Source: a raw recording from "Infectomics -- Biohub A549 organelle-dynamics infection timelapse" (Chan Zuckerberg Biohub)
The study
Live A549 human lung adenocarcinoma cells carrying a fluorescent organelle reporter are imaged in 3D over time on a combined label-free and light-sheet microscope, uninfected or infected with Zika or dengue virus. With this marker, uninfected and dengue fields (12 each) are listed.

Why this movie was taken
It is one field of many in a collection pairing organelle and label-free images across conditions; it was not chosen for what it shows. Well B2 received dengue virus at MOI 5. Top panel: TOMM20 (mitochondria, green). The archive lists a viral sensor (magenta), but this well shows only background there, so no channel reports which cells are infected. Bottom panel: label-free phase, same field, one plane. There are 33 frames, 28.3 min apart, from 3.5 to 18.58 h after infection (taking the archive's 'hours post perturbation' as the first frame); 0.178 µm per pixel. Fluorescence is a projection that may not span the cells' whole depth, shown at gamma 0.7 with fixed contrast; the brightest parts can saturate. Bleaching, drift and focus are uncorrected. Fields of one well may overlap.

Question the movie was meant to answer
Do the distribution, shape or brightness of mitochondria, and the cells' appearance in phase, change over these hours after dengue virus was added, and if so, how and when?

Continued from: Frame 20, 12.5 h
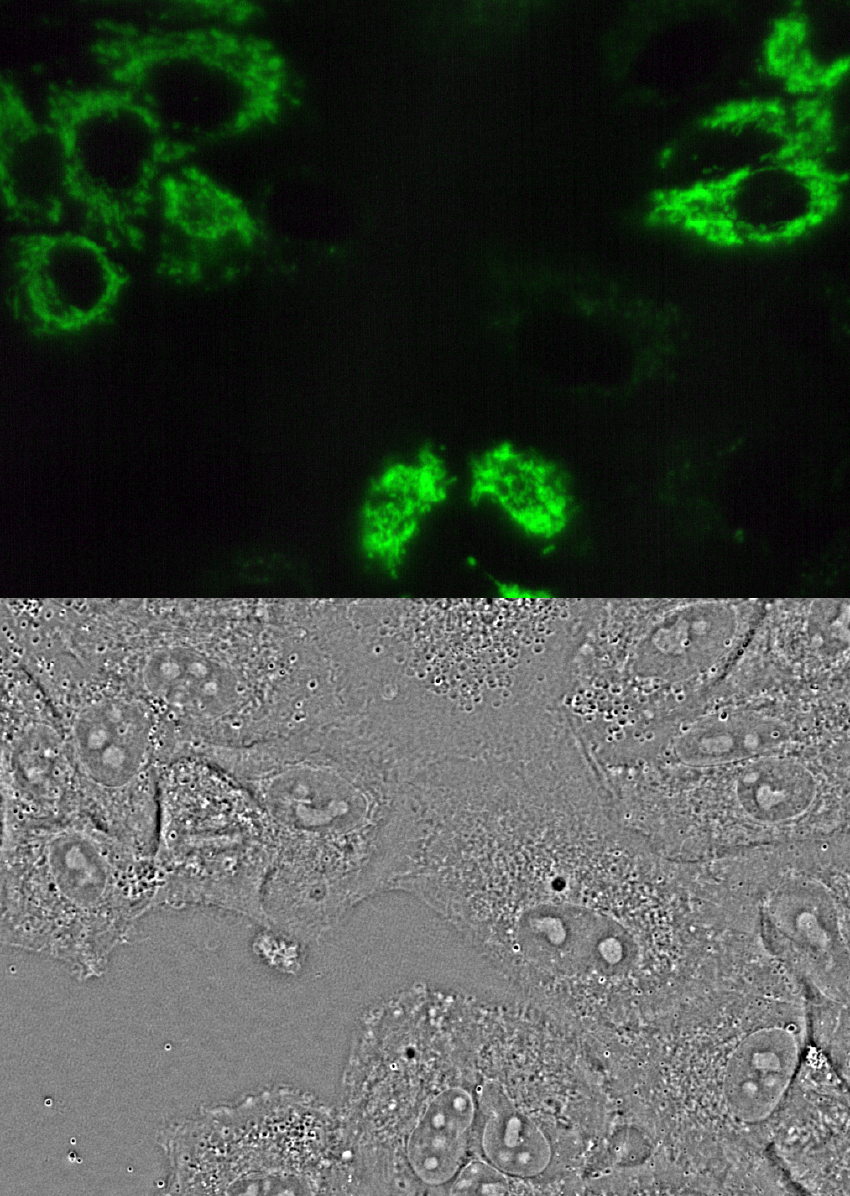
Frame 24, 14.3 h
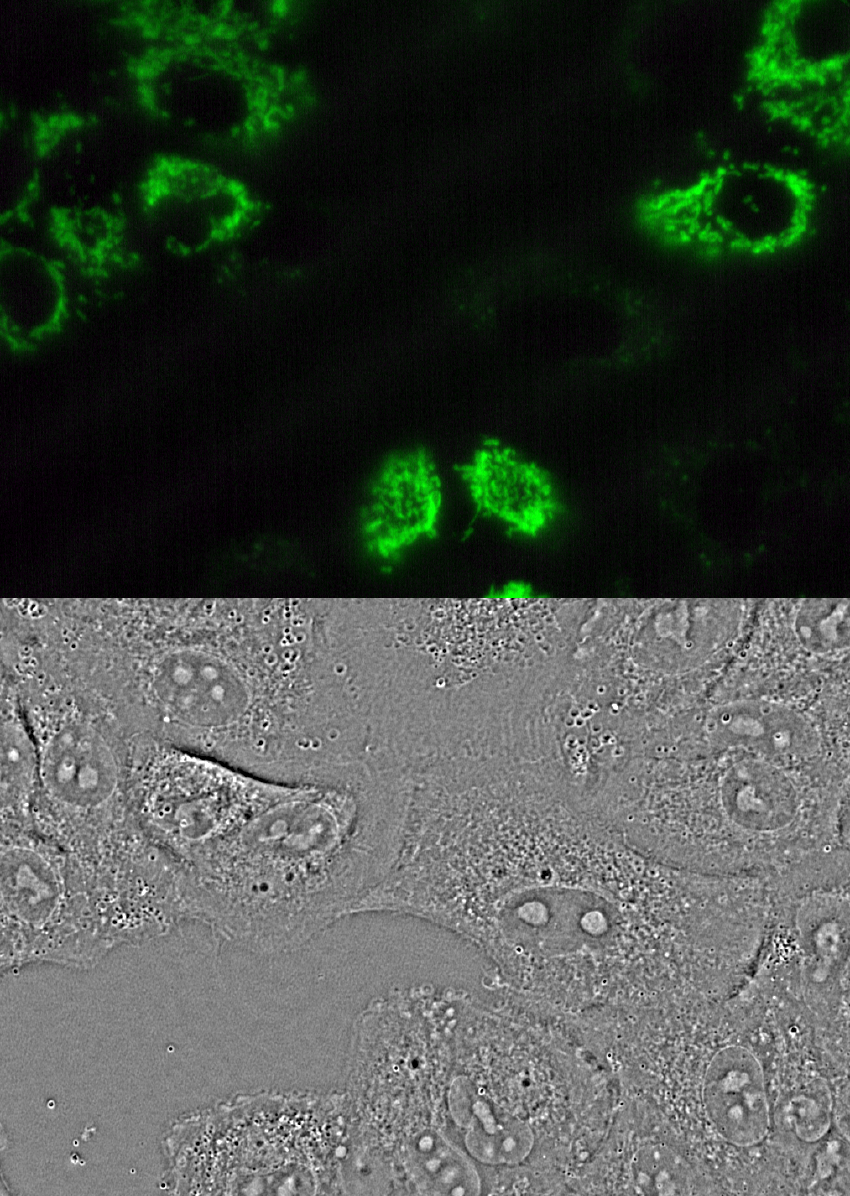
The granular and central cells contract together without dividing. The granular cell compacts at 12.9 h, lengthens against the central cell by 13.4 h, and by 14.3 h both lie beneath one taut, concave upper border, probably pulled by actomyosin. Its nucleus and nucleoli are clear again, with mitochondria forming a horseshoe around the nucleus, so mitosis is now unlikely. The lower-right cell also regains a clear nucleus with nucleoli by 13.4–14.3 h, so its thickening did not lead to rounding.

In the granular cell's left-hand neighbour, the mitochondrial ring breaks up from 13.4 h, leaving a mass below the nucleus and separate short pieces around it. Local fission is possible, but redistribution or a shifted imaging depth is as likely, since tubular rims persist nearby.

In the lower cluster, one nucleus that has carried a lobe and a notch since at least 6.8 h bends into a kidney shape at 12.9–13.4 h and lengthens again by 14.3 h. The TOMM20 mass above it stays bright, rounding up at 13.4 h and then extending short strands. Crowding could explain both. Nothing here is specific to dengue.

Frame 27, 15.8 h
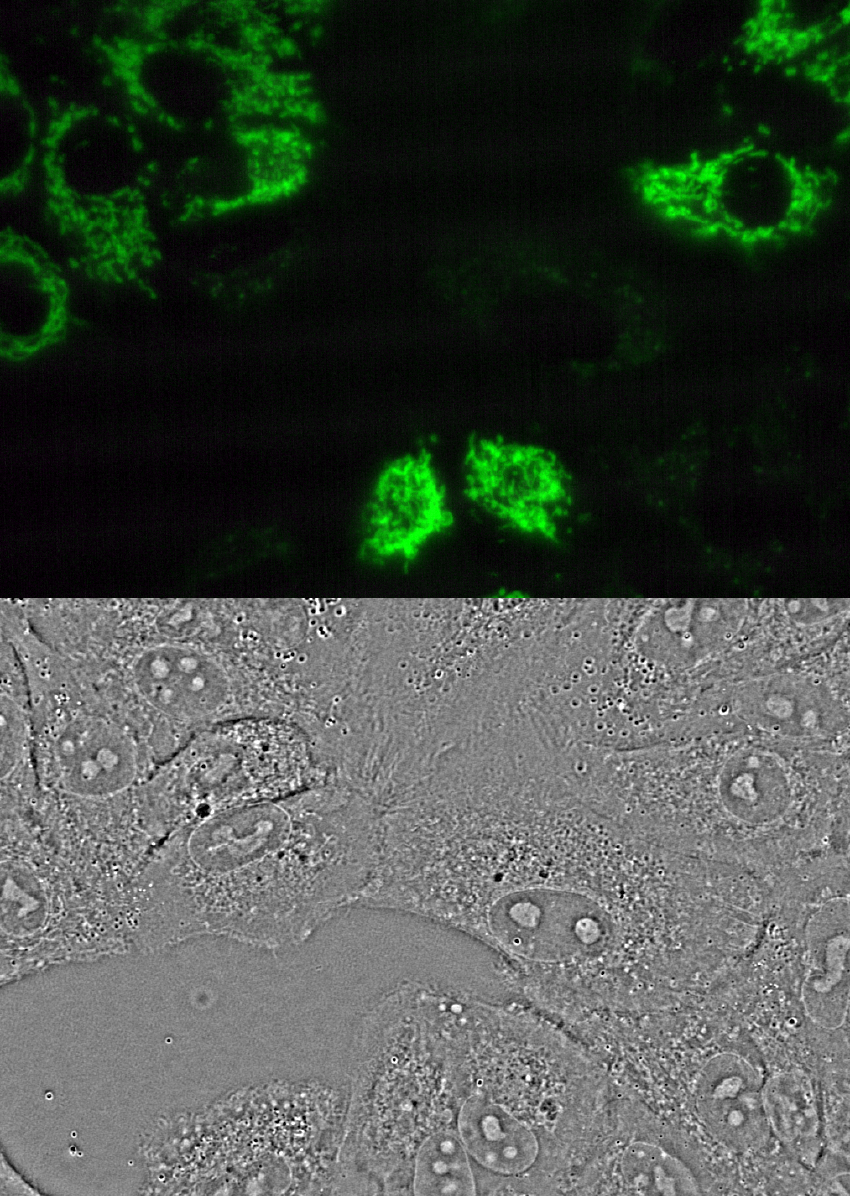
The granular and central cells are pivoting past each other as the tension that shaped them eases. Their shared taut border buckles at 14.8–15.3 h. Their nuclei, side by side at 14.3 h, lie one above the other by 15.8 h but stay roughly 13–17 µm apart, so the pair turns rather than separates. By 15.8 h the central cell has flattened, with a smooth oval nucleus, while the granular cell stays thick between dark seams. Its TOMM20 horseshoe becomes a mass on one side of the nucleus with a strand beneath, probably through nuclear movement or transport. Fine lines in the flat lamella above now converge on the central cell's contact, probably actin bundles or membrane wrinkles under traction.

The left-hand neighbour regains a mitochondrial ring from 14.8 h, so the break-up noted at 14.3 h was not lasting fragmentation. The lower cluster's lobed nucleus is pinched to a narrow neck at 14.8–15.3 h, its small lobe almost cut off, yet is a smooth oval by 15.8 h, supporting reversible crowding or pressure over nuclear damage. Its right TOMM20 mass opens into clearer tubules.

At the gap, the bottom-edge cell throws out a ruffled lamella at 15.3 h and withdraws it by 15.8 h, while another cell's smooth edge advances from the far side. Nuclei and adhesion remain intact, with no field-wide mitochondrial change attributable to dengue.

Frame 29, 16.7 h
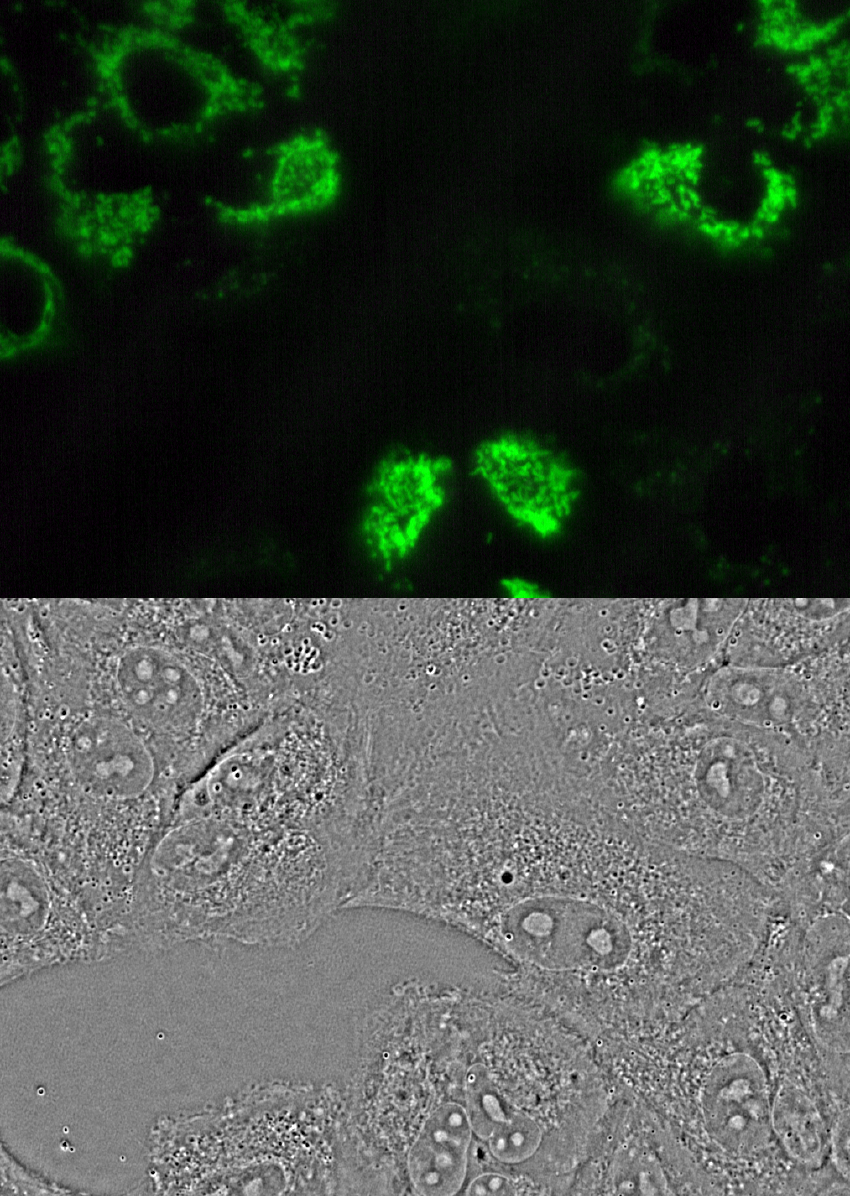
The granular and central cells are relaxing from their shared contraction, while the right-hand cell rearranges its mitochondria without clear signs of damage. The granular cell loses most of its dark seams by 16.7 h, keeping one at its upper-left border, and its free side flattens. Its TOMM20 mass rounds up beside the nucleus with a strand still trailing below. The pair keeps pivoting: the central cell's nucleus slides roughly 6 µm along the granular cell, away from the large flat cell, while the two nuclei stay about as far apart as at 14.3 h.

The right-hand cell's TOMM20 ring, nearly closed through 16.2 h, opens on one side at 16.7 h, and its tubules look shorter and thicker. Its nucleus also shifts and narrows, so nuclear movement or a changed imaging depth with softer focus could explain this. Fission or swelling remains possible, but fine tubules persist in the lower cluster.

There, the rounded nucleus becomes deeply indented again, on the side facing the neighbouring nucleus that now lies against it, supporting recurrent, reversible pressure. No cell detaches, and dengue still cannot be assigned a role.

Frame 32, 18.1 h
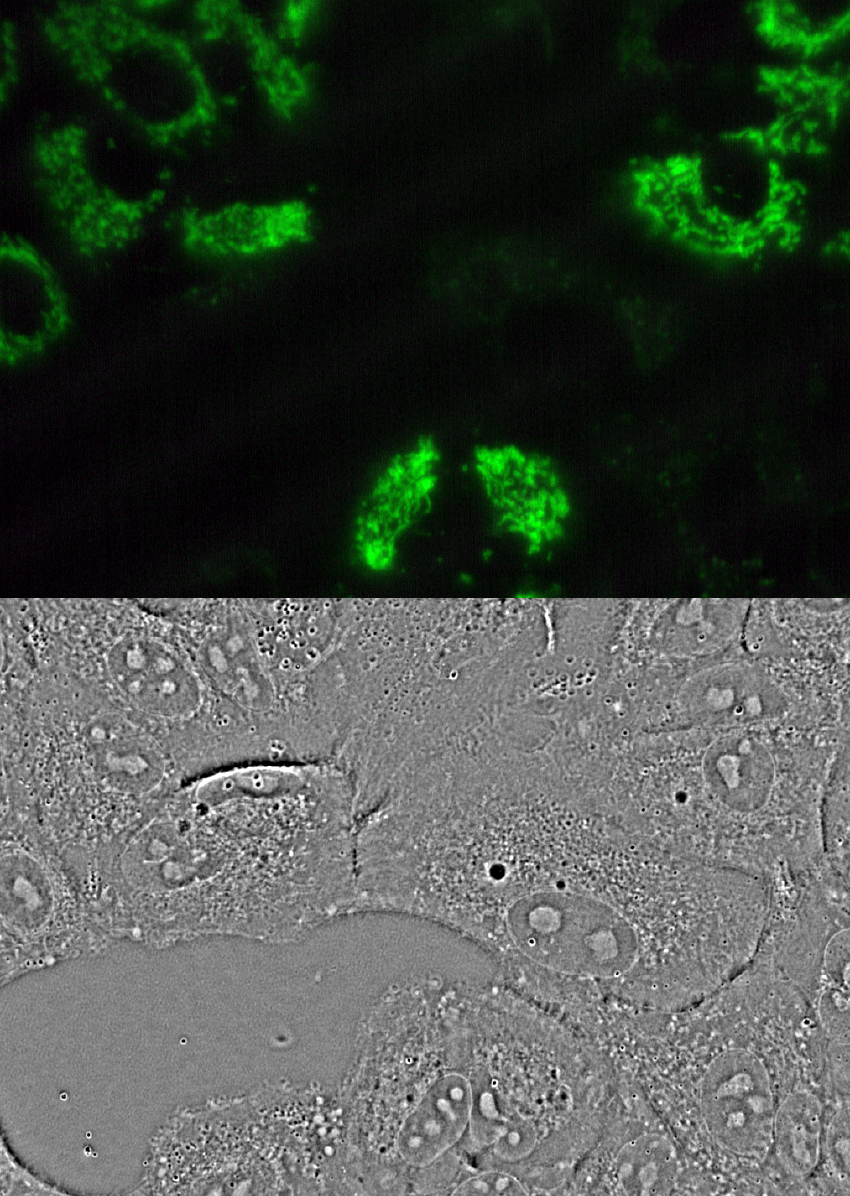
The granular cell contracts again, so the relaxation I described at 16.7 h was brief. Its remaining dark seam lengthens into a taut arc by 17.6 h, and by 18.1 h its nucleus lies flattened along that border, with nucleoli still visible. Its TOMM20 mass changes from a rounded patch beside the nucleus to a bar beneath it, probably squeezed between its nucleus and the central cell's. A dark, fan-like seam grows at their contact with the large flat cell, whose far border also steepens from 17.6 h. Shared traction would explain this, though a shift in phase focus could sharpen several borders together.

The right-hand cell's mitochondria stay open as a cup, but fine tubules are resolved in it again at 18.1 h, which weakens swelling or fission as the cause of its thicker look. The lower cluster's left mass narrows into a crescent with fine strands. A few short pieces over the nuclei come and go, possibly out-of-plane tubules. No cell detaches, and a dengue effect is still not evident.

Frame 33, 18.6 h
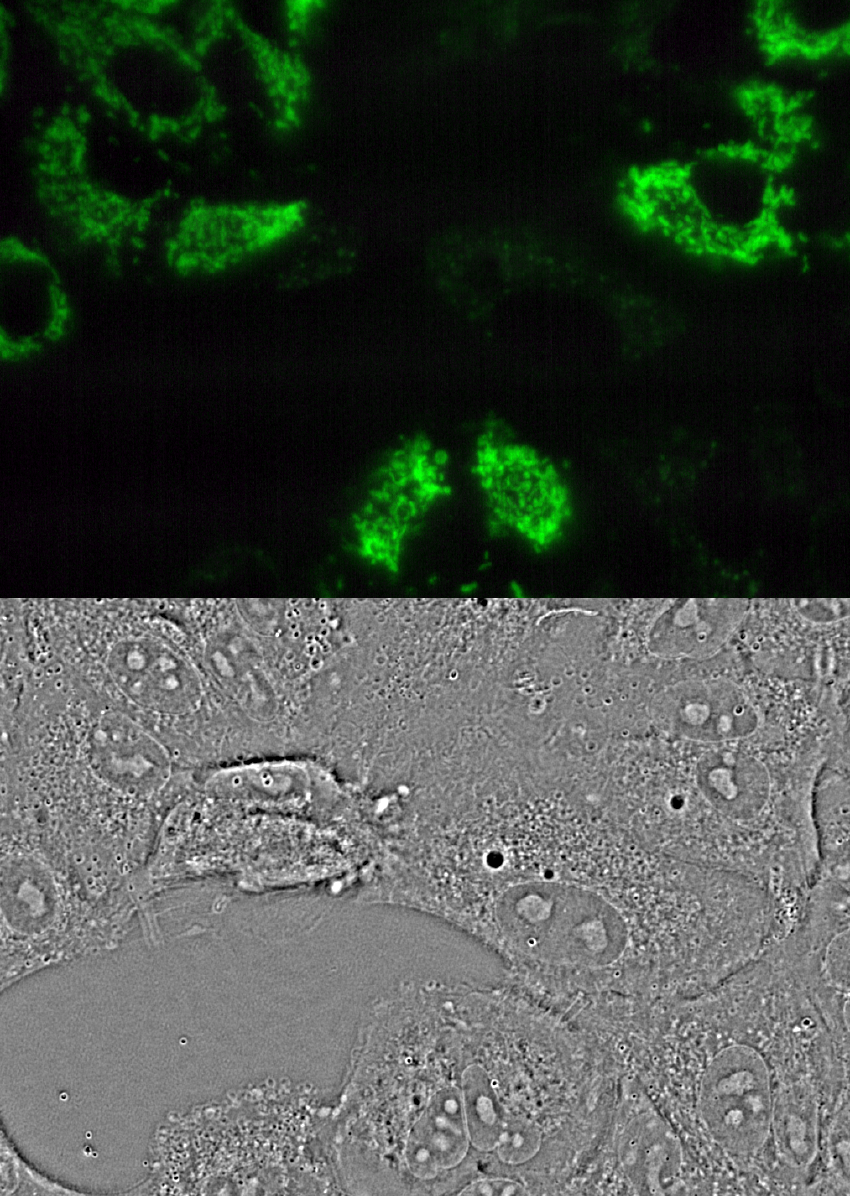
The central cell contracts abruptly, the sharpest change in cell shape so far. Its free edge withdraws roughly 7 µm from bare substrate, leaving fine strands that are probably retraction fibres. Its body becomes thick and rough, its nucleus is no longer clear, and rounded blebs or vesicles appear at its contact with the large flat cell. Strong actomyosin contraction with partial loss of adhesion fits; mitotic entry, early death or infection stress remain possible, and the movie ends before the outcome. Its faint reporter reveals little about its mitochondria. The granular cell stays contracted, but its nucleus remains visible and its TOMM20 bar broadens into a wedge.

The right-hand cell's mitochondria again appear as a near-complete ring, but the closing arc runs into the mass of the neighbour above, so it may be that cell's mitochondria overlapping rather than a ring re-forming. The lower cluster's masses look coarser, with a few round profiles roughly 2 µm across, either swelling, curled tubules or membranes around vesicles. Uninfected fields of this dataset also show coarse, short mitochondria at this time, and strongly contracted or rounded cells at other times. Through 18.6 h, no sustained field-wide mitochondrial change is evident, and without infection status neither this nor the late contraction settles dengue's effect.

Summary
These A549 cells form a loose migrating sheet. Cell bodies spread and contract, probably through actin protrusion and actomyosin tension, while nuclei travel and mitochondria are rearranged around them. From 3.5 to 6.3 h, flat cells spread over bare substrate and close a notch, and the granular cell's nucleus moves roughly 14 µm away from its free-edge corner, past its mitochondria. TOMM20 dimmed in every bright cell at 5.4 h, and over bare substrate, then recovered, which fits a faulty recording of that frame. From 6.3 to 9.6 h the large flat cell's nucleus moves about 20 µm toward the gap. From 9.6 to 11.5 h, the granular cell's nucleus returns roughly 9 µm toward the free edge, and several cells show perinuclear TOMM20 rings. From 12.5 to 16.7 h, the granular and central cells contract, pivot past each other and relax. One neighbour's ring breaks up and re-forms, and a lower-cluster nucleus, lobed for hours, is pinched to a narrow neck at 14.8–15.3 h, rounds, and indents again. Contraction returns by 18.1 h. At 18.6 h the central cell thickens abruptly, withdraws its edge and forms blebs or vesicles. The gap shrinks by about a third. I saw no division or complete detachment among the followed cells.

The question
Partly. Mitochondrial distribution and shape and the phase appearance do change, but mostly cell by cell and often reversibly. TOMM20 patches and crescents (3.5, 6.3 h) become more rings (11.5, 15.8 h), largely because nuclei move past the mitochondria, though imaging depth could contribute. The lower cluster's masses are compact by 6.3 h and look coarser with round profiles at 18.6 h. I see no sustained field-wide fragmentation, elongation or brightness change. The clearest late phase change is the central cell's contraction (18.6 h). None can be attributed to dengue: infection status is unknown, and two uninfected fields from another well also show crescents, rings, coarse short mitochondria, dark contractile seams and rounded cells. In another well given the same virus dose, the sensor brightens in many nuclei between about 10 and 16 h, so infection may well be advancing here too, but this well cannot show it. In A549 cells, dengue protease cleaves mitofusins, and impaired fusion was reported 24 h after infection [PMC4696832], so such an effect could fall outside this movie.

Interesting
1. The granular and central cells contract repeatedly, ending in the strong contraction at 18.6 h. This could be coupled traction across their contact or, at the end, early death or mitotic entry. I am fairly sure of the recurrence, unsure of its cause. Myosin and caspase reporters, myosin inhibition and longer imaging would test this.

2. The upper flat region holds many dense round granules at 3.5 and 6.3 h but far fewer by 18.6 h, while the large flat cell gains a few large dark bodies. If lipid droplets, they might be consumed or coalescing, and dengue has been reported to deplete droplets by autophagy [PMC3185800]. However, countable granules fall about 28% across this field and 20–32% in two uninfected fields, so most of the loss needs no virus; culture conditions, movement or focus could explain it. A lipid dye with an infection stain, in volumes beside uninfected controls, would test this.

3. The lower cluster holds a round, hollow TOMM20 body, 2–3 µm across, from 7.3 to 10.6 h, with a matching outline in phase at 8.2 and 9.6 h, and similar ones late. It could be a swollen mitochondrion or a vesicle wrapped by mitochondria; a curled tubule is less likely. Nearby, a nucleus deforms strongly and recovers, probably under neighbour pressure. I am fairly sure of both observations, unsure of any link. A matrix marker, membrane-potential dye, lamin label and faster volumetric imaging would help.

